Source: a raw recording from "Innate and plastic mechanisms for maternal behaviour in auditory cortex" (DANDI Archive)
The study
Mouse pups away from the nest emit ultrasonic distress calls, and virgin females can learn to retrieve them while co-housed with a mother and litter. The authors imaged calcium in excitatory or inhibitory neurons of female auditory cortex during pure tones, recorded pup calls and calls made faster or slower, in pup-naive and pup-experienced animals, to ask how much call sensitivity is innate and how experience and oxytocin shape it.

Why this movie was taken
It is one of many recordings, and was not chosen for its content. Mouse EV105 (C57BL/6) is a pup-experienced virgin; left auditory cortex, in vivo. One grey panel, two-photon imaging of a calcium indicator (type not recorded) in inhibitory neurons; brighter means higher calcium, which rises with firing. Pup calls with changed inter-syllable interval were played; the session name appears to list calls 61f and 71b, but sound times are not stored, so brightening cannot be tied to a particular sound. The clip is 59.14 s, 232 frames, about 3.9 per second, from raw frames 23-256 of 1220. Running mean of 3 frames (0.8 s), light smoothing, fixed contrast, gamma 0.7, enlarged 1.5-fold; no motion or bleaching correction. Scale not recorded; orientation may be rotated or mirrored.

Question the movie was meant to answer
Which inhibitory neurons, if any, change brightness while tempo-morphed pup calls are played, and when, how strongly and for how long?

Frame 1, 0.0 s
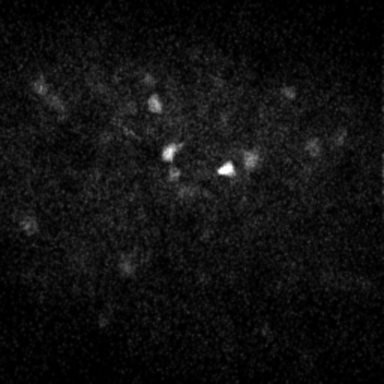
Inhibitory interneurons of the left auditory cortex are the labelled cells here, a sparse minority (roughly 10-20% of cortical neurons in other work) scattered among excitatory neurons that carry no indicator and stay dark. Sound reaches this circuit through the thalamus and excites both classes; the interneurons then release GABA, which limits how strongly, how long and how selectively excitatory cells fire. When an interneuron fires, calcium enters through voltage-gated channels and brightens the indicator, typically within a fraction of a second and fading over a second or so. The experiment probes whether these cells in a pup-experienced virgin follow calls whose syllable spacing has been altered, since rhythm helps identify a pup call.

At the start, about a dozen somata stand above the diffuse neuropil, unevenly. A triangular cell is brightest, with a fainter, rounder neighbour beside it; another bright cell extends a short process, probably a proximal dendrite, and has a small dim cell next to it. An oval cell is moderately bright, and the rest are barely visible. The bright cells may be firing, but high indicator expression, sharper focus or poor health would look the same in one frame. Only changes over time can separate these.

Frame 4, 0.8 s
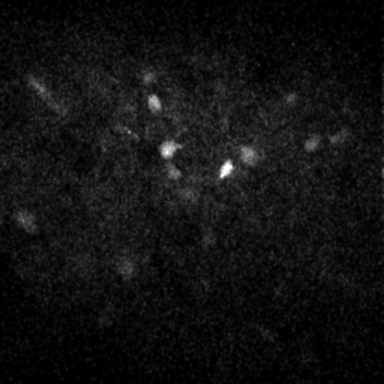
The cortex is moving slightly through the focal plane, while the diffuse web of interneuron dendrites and axons around the somata begins to brighten. This neuropil rises by about 14% across the field in 0.8 s. In visual cortex such signals reflect many processes summed together (PMC5519560), so calcium is probably rising in the network, although no single soma shows a clear response.

The brightest cell goes from a triangular to a narrow, slanted profile, and the patchy structure far to its side resolves into a thin, straight line, probably a dendrite or other process now lying in focus. Living neurons do not reshape their somata in under a second, and calcium entry would brighten a cell without redrawing its outline. Several cells change outline together as the field jolts sideways, which fits the brain shifting, probably with posture, breathing or muscle movement, so that each soma is cut at a different level. The triangle was therefore one slice through that cell, not its true shape. It stays bright throughout, so sustained firing and high resting fluorescence remain indistinguishable.

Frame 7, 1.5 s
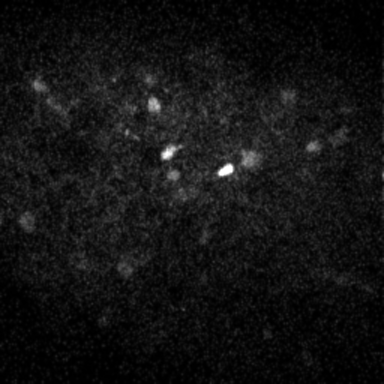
Calcium is probably rising across the interneuron network, because the neuropil between the somata keeps brightening, by a further 13% or so in 0.7 s. The rise is spread over the whole field and does not follow any cell's outline, so a new section through a few somata cannot explain it. The brain is moving at the same time, and movement and arousal alter interneuron firing in other work, but the cause here is unknown.

The somata themselves show no calcium rise that can be separated from the shift. Most outline change comes by about 1.3 s, after which the profiles hold nearly steady, so the tissue has paused at a new depth. The process-bearing cell narrows to a slanted profile with its process still attached, while the small cell beside it rounds up and separates more clearly. The brightest cell swings into a plump, oblique oval and its rounder neighbour becomes more diffuse. The distant line breaks into a compact spot with a faint tail, so what I called a process may include a small cell body or a process crossing the plane obliquely.

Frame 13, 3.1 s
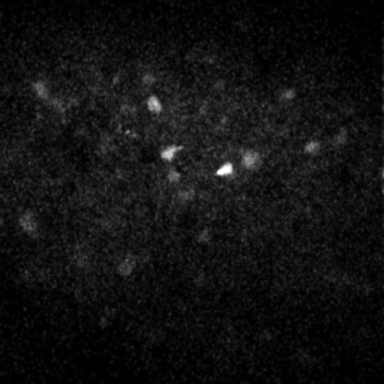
The neuropil wave peaks near 1.8 s, about 26% above its usual level, and then fades by roughly half within 1.3 s. A rise over about two seconds followed by a decay on a similar scale is the first calcium-like event in the movie, and it belongs to the mesh of interneuron processes, which pools many cells, rather than to one soma.

Meanwhile the plane shifts again. The profiles hold until about 2.0 s, then change over the next half second or so and stay changed. The brightest cell tapers from a plump oval to a slanted wedge, while the process-bearing cell loses some somatic brightness as its process becomes longer and clearer. Falling calcium could dim that soma, but would not by itself reveal more of the process, so a new cut through the cell is likelier. A thin neurite breaks into separate spots, as expected when a winding process slips partly out of the plane. The wedge is not the triangle of the first frame, so the cortex has not simply returned to its starting depth. The oval cell gives no sign of a strong response.

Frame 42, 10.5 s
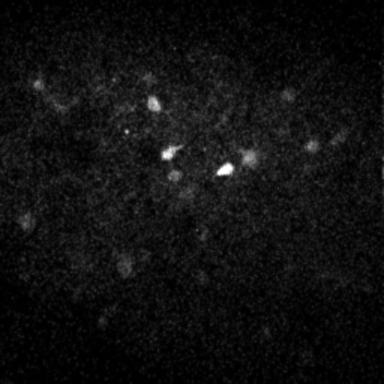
The interneuron network quiets and then gives a weaker wave: the neuropil falls to its usual level by 4.6 s, rises about 14% to a peak near 6.9 s and subsides by 9.2 s. No soma gives a strong response with it. The dim patch between the oval cell and the brightest one is slightly clearer near 7 s, too weakly to separate from focus.

The brain keeps shifting in depth. The process-bearing soma does not hold one brightness but dips and recovers, near 4.9, 5.9 and 9.5 s, each time with a change of outline, which fits a plane moving to and fro better than repeated short bursts of firing. The brightest cell plumps near 5.6-6.2 s and narrows again, and the nearby neurite spot fades around 6.1-6.7 s and is sharp again by 7.2 s, as a thin process would when crossing the focal plane. The distant spot and tail now appear as a compact spot and a curved process.

The oval cell changes little. If calls played here, they evoked no large, sustained response in these somata; weak or very brief ones could be missed, and the brightest soma is partly saturated.

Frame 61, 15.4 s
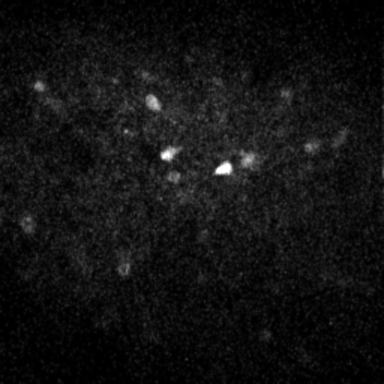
Activity in the interneuron network starts to climb at the end of this interval: the neuropil gives a modest wave near 12.8 s, falls back, and then brightens by about 17% between 14.6 and 15.4 s. The rise is field-wide, so it points to many processes together and not to one cell.

Near 12.0-12.8 s the cortex makes a brief excursion: the process-bearing soma dims and changes outline, its small neighbour dims, the sharp neurite spot fades, and the distant spot and its process merge into a streak. Most of this reverses by 13.8 s. A shared dip and recovery with changing outlines points to displacement rather than to several cells falling silent together.

By 14.6-15.4 s the small neighbour, and then a dim soma farther away, show a brighter rim around a darker centre. The indicator is probably kept out of the nucleus, as in healthy cells in other work, and the plane now cuts through their middles. The brightest soma shows no such centre, even at 12.3-12.5 s when it drops below display saturation. That fits indicator filling its nucleus or a section missing the nucleus. Its steady brightness is weak evidence of sustained firing.

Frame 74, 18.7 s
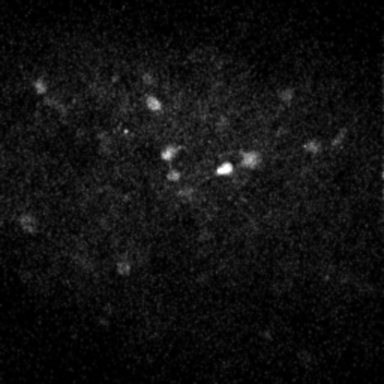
The interneuron network stays active here: the neuropil peaks near 15.6 s, about 22% above its usual level, holds to about 17 s and then fades. The small cell beside the process-bearing soma brightens with it. Its signal above local background roughly doubles from its dip just before 15 s, and it stays high from about 16.4 to 18.2 s before starting to fall. A calcium rise is plausible, because it outlasts the brief focus change around it. However, its dark centre also fills in, so a new section explains part of the gain.

The cortex jolts sideways and in depth at about 16.1-16.4 s, when the brightest soma dims and broadens while its neighbour becomes larger and rounder; by 16.9 s both have largely reverted. A shift that grazes one soma and cuts the other more fully explains this better than inhibition of one by the other. The jolt follows the start of the neuropil rise, so it did not trigger it; both may belong to one bout of movement or arousal, which is a guess.

By 18.2-18.7 s a thin neurite shows between the process-bearing soma and the small cell. It may belong to either or just pass by, so it is no evidence of a synapse.

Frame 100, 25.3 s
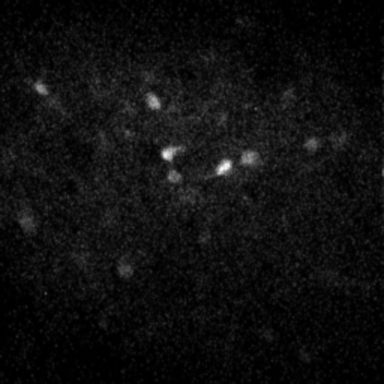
The interneuron network settles: the neuropil falls about 14% from 18.7 s to a low by 21.8 s, shows one small rise near 23.0 s and is low again at the end. No soma gives a calcium transient that can be told from focus.

The cortex makes two clear excursions. Near 23.3-23.6 s, and again between 24.6 and 25.3 s, the brightest soma dims and narrows into an oblique oval while its neighbour looks rounder and more even. Lower firing could dim one soma, but it would not also change the outline of the next. The same pairing appeared near 16.4 s, suggesting that the brain revisits a similar depth. At the end the sharp neurite spot fades, and a thin neurite, probably a dendrite, trails from the brightest soma.

The process-bearing cell goes on dipping and recovering about every two seconds, with its process staying visible. Such a regular beat fits a rhythmic shift of the tissue, perhaps breathing or pulse sampled too slowly to follow, better than firing. The small neighbour's dark centre returns by 24.3 s, consistent with the plane again crossing its nucleus. The oval cell shows no clear response.

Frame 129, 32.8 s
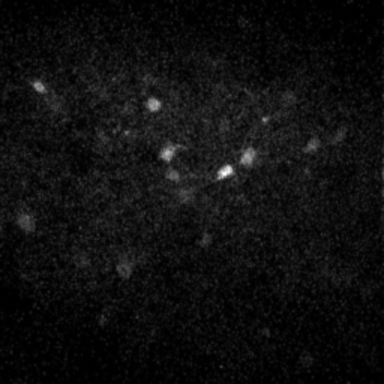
A neurite beyond the brightest soma's rounder neighbour lights up, probably with calcium. A spot on it emerges at about 31.2 s, reaches roughly four times its earlier brightness by 32.0 s and is still bright at 32.8 s, with a thin process leading from it; a second spot farther along brightens at 31.5-32.0 s. Earlier passes through similar depths never revealed them, and they appear while the somata still hold their outlines. Entry of a new process into focus is possible, but a local calcium rise in a dendrite or axon is likelier.

The somata show no separable transient. By 26.6 s the brightest soma regains its compact wedge and brightness, then largely holds them to 31.5 s apart from a brief change of outline near 30.2 s, when the process-bearing soma also distorts toward its small neighbour. That recovery fits refocusing better than several seconds of new firing.

By 32.8 s the brightest and process-bearing somata are dimmer, the rounder neighbour is narrower, and the familiar neurite spot has nearly gone, so the plane has moved. The oval cell now looks round, so its shape depends on depth too.

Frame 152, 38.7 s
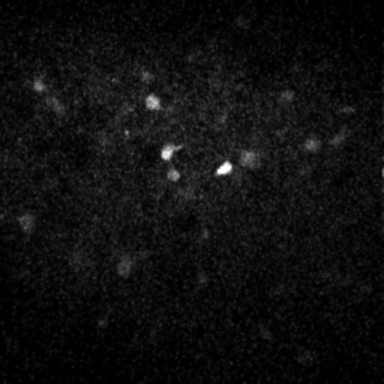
A branched neurite near the far soma and its oblong companion fires into view, the clearest calcium-like event so far. It is almost dark at 32.3 s, appears at 33.0-33.3 s, is brightest at 34.0-34.3 s at about four times its earlier level, halves by about 35.3 s and is still faintly visible at 38.7 s. A rise within a second and a slow decay, lasting through several swings of the focal plane, fit calcium entering a dendrite or axon better than refocusing. The spotted neurite nearby stays bright to about 34.3 s and is gone by 34.8-35.1 s. Whether a call drove either cannot be known.

The somata show only the plane moving back. By 33.8 s the brightest soma recovers its wedge and brightness and its trailing neurite disappears, while the rounder neighbour becomes broader and more diffuse. The process-bearing cell dips near 35.1 and 37.6 s and recovers each time, but it is no brighter than at other moments when its neighbours have the same outlines, so it gives no evidence of a response. The oval cell changes outline more than brightness. The neuropil is near its lowest level, so this is local activity in a quiet network.

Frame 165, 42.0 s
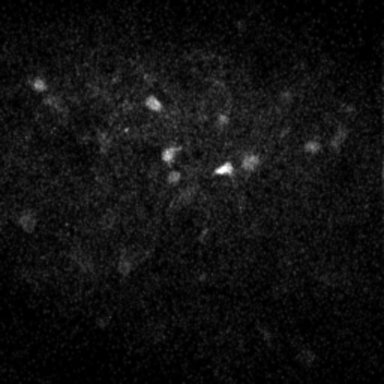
An interneuron between the oval cell and the brightest one probably fires. Its dim soma begins to brighten at about 41.0 s and by 42.0 s stands roughly three times higher above local background. Such a fast onset fits calcium entering with a burst of spikes. The cortex shifts at the same moment, but earlier frames in which the surrounding cells have similar outlines never show this soma so bright, so refocusing is the weaker explanation. In another recording of the same field this cell brightens severalfold for seconds, so it can respond.

The neuropil also rises by about 20% from 39.4 s, after its quietest stretch, so the soma joins a wider increase in network activity. The branched neurite that lit up earlier brightens again near 39.4 s and then fades.

The other somata follow depth. Near 39.7 s the process-bearing soma dims and stretches, its small neighbour smears and the neurite spot fades, all largely reversed by 40.5 s. The brightest soma goes from a broad profile at 41.0 s to a triangle with a drawn-out tip. At 41.0-41.5 s a distant dim soma shows a rim around a darker centre, again consistent with indicator excluded from the nucleus.

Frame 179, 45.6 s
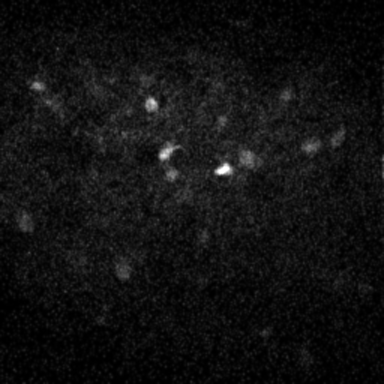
The interneuron between the oval cell and the brightest soma peaks at about 42.2 s and then decays over seconds, as calcium does after a burst of firing. It drops by about a quarter to 43.5 s, rises again slightly at 44.0 s, perhaps with a second burst, and falls by 45.6 s, when it is still about twice its earlier level above background. The focal plane swings at least once in this time, and neighbouring somata dip and recover with it, but this cell's fall does not follow those swings. Focus probably modulates the signal without causing it. Which sound, if any, evoked it is unknown.

The neuropil stays raised and peaks again near 44.8 s, so the network remains more active than in the previous ten seconds.

Elsewhere the changes are sections. The oval cell rounds up, the brightest soma turns from a drawn-out triangle into a compact wedge, and the neurite spot fades near 43.8 s, returns at 45.1 s and is lost again at 45.6 s. The process-bearing soma dips near 43.8 s and recovers, and by 45.6 s its process extends as a thin, curved line, probably a dendrite now lying along the plane.

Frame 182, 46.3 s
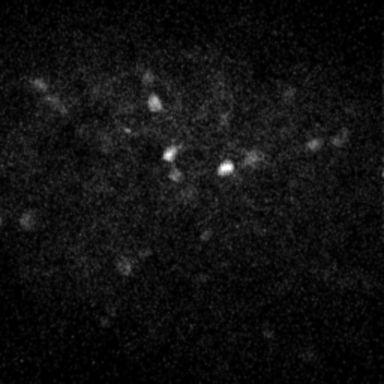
The cortex makes its largest sideways jolt of the movie so far, with a change in depth, and most soma changes here follow it. From about 46.1 s the somata drift together in one direction as their outlines change: the brightest soma fills from a wedge into a plump oval, its rounder neighbour becomes more diffuse, and the oval cell broadens and slants. The process-bearing soma stays bright while its long, curved process shortens to a stub, so the dendrite is probably leaving the plane rather than the cell changing its firing. The neurite spot returns by 46.1 s.

The interneuron between the oval cell and the brightest soma is still decaying. At 46.1 s a faint, curved line appears to rise from it, perhaps its dendrite, and by 46.3 s its soma is blurred. The plane is therefore probably moving off its centre, but its signal is still clearly above the level it had before it brightened at 41 s. A slow calcium decay seen through a moving plane accounts for both. The neuropil dips at the same time, so the wave of network activity has eased for the moment.

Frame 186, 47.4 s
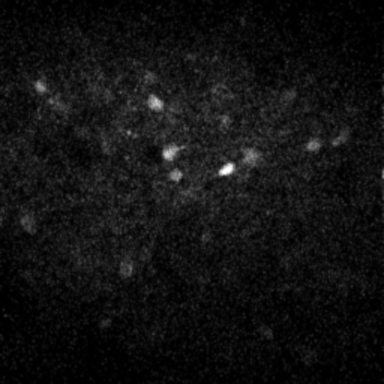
The interneuron network becomes active again: the neuropil brightens by about 16% in one second, just after the jolt. The small cell beside the process-bearing soma gains about a third above background as it tightens into a rounder profile. That could be calcium joining the wider rise, but its changing outline makes focus an equal explanation.

The plane keeps shifting. The brightest soma narrows from a plump oval to a slanted profile, mostly by about 47.1 s, but stays very bright. This recalls its outline near 0.8 s and suggests a thinner cut rather than a drop in firing. The process-bearing soma becomes a little dimmer and more even as its stub lengthens again into a fine process by 47.4 s; the return within about a second supports the reading that the dendrite had only left the plane.

A distant soma resolves from a diffuse patch into a rim around a darker centre, again fitting a section through a nucleus that excludes indicator. The interneuron between the oval cell and the brightest soma is dim but still above its earlier resting level, with only a slight rise, so its calcium has probably not fully recovered.

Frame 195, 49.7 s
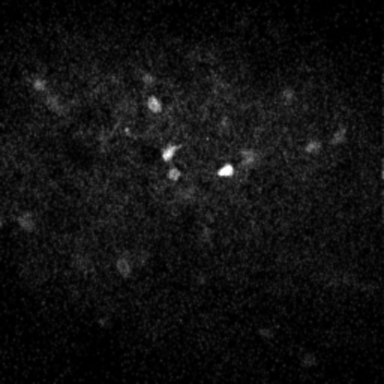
The network wave peaks and subsides: the neuropil reaches about 18% above its usual level near 47.9 s and is back close to it by 49.7 s. The small cell beside the process-bearing soma brightens with it, highest near 48.4 s. The same cell brightened with the wave at 15.6-17 s, and both times it was slightly brighter than in other frames with matching outlines, so a calcium rise shared with the network is likely, though its outline changes too. The interneuron between the oval cell and the brightest soma stays faintly raised to about 49 s and then reaches its resting level, ending a decay of some seven seconds.

Between about 48.6 and 49.2 s the cortex makes another excursion in depth: the process-bearing soma rounds up and dims as its process almost vanishes, and a faint soma emerges just beyond the small cell. The neurite spot, sharp at 48.1 s, nearly disappears and then returns. By 49.7 s the process-bearing soma is slanted and brighter, its process is back and the faint soma has receded, so this was refocusing.

A distant soma shows a clearer rim around its dark centre, consistent with a nucleus that excludes indicator.

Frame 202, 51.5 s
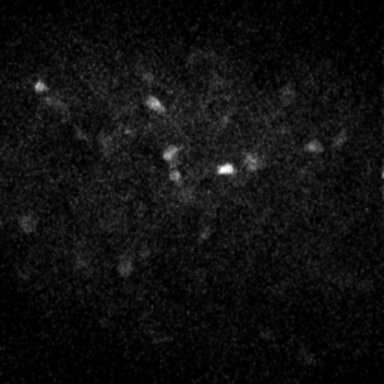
The interneurons hold near baseline for about a second, then the cortex slides to another depth from about 50.9 s and stays there, with no calcium transient separable from the slide. The process-bearing soma dims and broadens as its dendrite shortens almost to nothing, and a faint link to its small neighbour reappears. The oval cell stretches into a slanted profile with a tapered end, and the neurite spot nearly vanishes by 51.5 s.

Other cells gain signal over the same half second. The rounder neighbour of the brightest soma becomes clearer while that soma flattens and dims slightly, the pairing seen near 16.4 and 25.3 s. The distant spot beside the curved process also brightens into a compact body, probably a small soma or thick process entering focus. A calcium rise there remains possible, and a decay without further movement would support it.

The distant rimmed soma loses its dark centre, as expected if the plane has left its nucleus.

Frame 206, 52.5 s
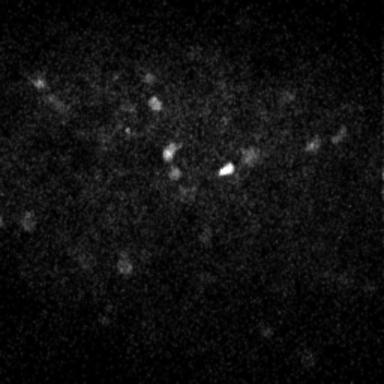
The cortex slides back toward its earlier depth, and the interneurons still show no calcium transient separable from that return. Most of the change comes by about 52.0 s, so the depth reached at 51.5 s was another brief excursion. The process-bearing soma brightens and narrows as its dendrite reappears and the faint link to its small neighbour is lost. Meanwhile the oval cell loses its tapered end and becomes compact, the brightest soma goes from a flattened profile back to a wedge, and its rounder neighbour grows broader and more diffuse. The neurite spot sharpens again. Firing could brighten the process-bearing soma, but would not reshape separate cells together.

The distant spot beside the curved process, the latest candidate for a calcium rise, dims progressively and spreads into a less compact shape. Because this decay comes with renewed movement and a changing outline, it favours the body leaving focus, although a small fall in calcium cannot be excluded.

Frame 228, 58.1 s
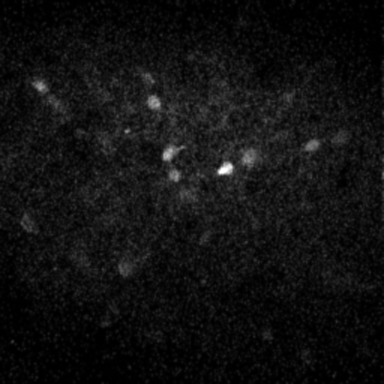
The interneuron network warms up slowly, with the neuropil rising by about 17% over the interval, but no soma gives a calcium transient separable from changes in depth. Outlines hold fairly steady to about 54.3 s. At about 55.0 s the brightest soma falls to its dimmest point so far, over a third below its usual brightness, and looks plumper. The process-bearing soma dims as its dendrite shortens, and the neurite spot is almost lost. All recover within about two seconds, the neurite spot only weakly. A common dip with altered outlines fits the plane grazing these cells better than a pause in their firing. It also shows that the brightest soma's output depends heavily on depth.

The distant spot beside the curved process brightens again at 55.0-56.3 s, just as the neurite spot fades, the same pairing as at 51.5 s. It has brightened this much in several earlier swings, which strengthens the case for refocusing over firing. By 58.1 s the brightest soma's neighbour is rounder and more compact, while of two distant somata one becomes a smooth oval and the other turns diffuse, as new sections would produce. The oval cell is somewhat dimmer than at the start and gives no clear response. Small responses cannot be judged without motion correction.

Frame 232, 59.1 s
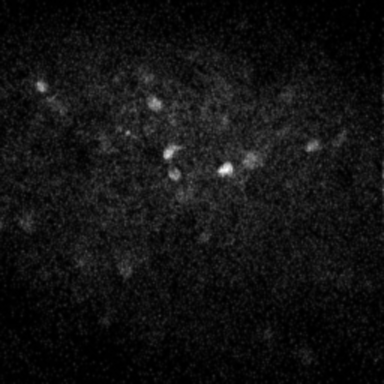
The interneuron network is rising again as the clip ends: the neuropil brightens by about 15% in the last second, to about a quarter above its usual level, matching the wave at 1.8 s. The rise covers the field, so it is probably calcium in many interneuron processes, and the clip stops before it can decay.

The somata show only new sections. The brightest soma narrows to a slanted profile at 58.6 s, then fills into a slightly dimmer wedge by 59.1 s. The process-bearing soma narrows as its dendrite fades toward the tip, and its small neighbour opens into a rim around a darker centre, as when the plane crossed its nucleus before. The diffuse distant soma thins to a streak and the distant spot becomes compact.

Over the minute, the interneurons gave field-wide neuropil waves, one convincing soma response at 41-49 s and two brief neurite events at 31-35 s and 33-42 s, while the bright somata varied mainly with depth. None can be assigned to a call, because sound times are unknown. Motion-corrected traces aligned to repeated calls would show whether any of this follows altered tempo.

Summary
Cortical interneurons receive sound-driven excitation and release GABA, which in other work limits the strength, duration and selectivity of excitatory firing. Here about a dozen labelled interneurons in a pup-experienced virgin's auditory cortex report their firing through calcium. The network was not silent. Its neuropil, the mesh of interneuron dendrites and axons, brightened across the field in waves that peaked near 1.8, 15.6-17, 44.8 and 47.9 s and at the end, 10-26% above its usual level, with smaller ones between and its lowest level at 35-40 s. In other tissue such signals pool the activity of many processes (PMC5519560, PMC6338468). Against this, one dim interneuron brightened about threefold in a second at 41-42.2 s and decayed to about 49 s, and two neurites lit up at 31.2-34.6 s and from 33.0 s. The small cell beside the process-bearing soma rose with the waves at 16-18 and 48 s, probably partly through calcium.

The bright somata varied mainly with depth. The plane swung about every two seconds throughout, redrawing outlines and hiding and revealing processes, with larger sideways jolts near 0.8, 16, 26 and 46 s. The same cells remain recognisable from 0.0 to 59.1 s, but several faded by 14-32% (the rounder neighbour most) while others did not, so slow drift or bleaching adds to the reversible movement.

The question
This movie answers the question only partly. One soma has a transient that focus does not explain: onset 41.0 s, peak 42.2 s, a small second rise at 44.0 s, half gone by 45-46 s and near rest by about 49.7 s. It was brighter than in any frame where the surrounding cells had matching outlines, and it gives larger, longer rises in another recording of the same field. The branched neurite rose about fourfold from 33.0 to 34.0-34.3 s and faded over several seconds; the spotted neurite rose about fourfold at 31.2-32.0 s and was gone by 35 s. The process-bearing soma's brightening at 36.6-38.7 s and the distant spot's at 51.5 and 55.0-56.3 s do not stand out from their ordinary focus swings. The brightest soma is partly saturated, so small rises in it could be missed. Sound times are not stored, so none of these events can be tied to a call, and tempo selectivity cannot be judged.

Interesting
1. Field-wide neuropil waves of interneuron processes accompany only some somata. They may reflect shared drive such as arousal, or responses to calls pooled over many cells. The waves are real in brightness, but their cause is a guess; blood-flow changes could contribute. Sound timing, pupil and body video, and a second, calcium-insensitive fluorophore would separate these.

2. The plane swings about every two seconds, and similar dips of the same soma occur during tones in this animal, so this looks mechanical and not call-driven. Breathing or pulse sampled at 3.9 frames per second could appear this slow. Faster imaging with respiration recorded would test it. The three jolts near 0.8, 16 and 46 s fell within about two seconds of a neuropil peak, but the one near 26 s did not, so a link between movement and network activity is only suggestive.

3. The brightest soma never shows a dark nucleus, even in the few frames where it is below saturation (12.3, 16.4, 25.3, 47.1 and 55.0 s), whereas several dimmer cells do (15.4, 49.7 and 59.1 s). Indicator may fill its nucleus, which in other work accompanies disturbed calcium signalling (PMC5904127), or these sections may miss the nucleus. Unsaturated z-stacks with a nuclear marker and targeted recording would decide.

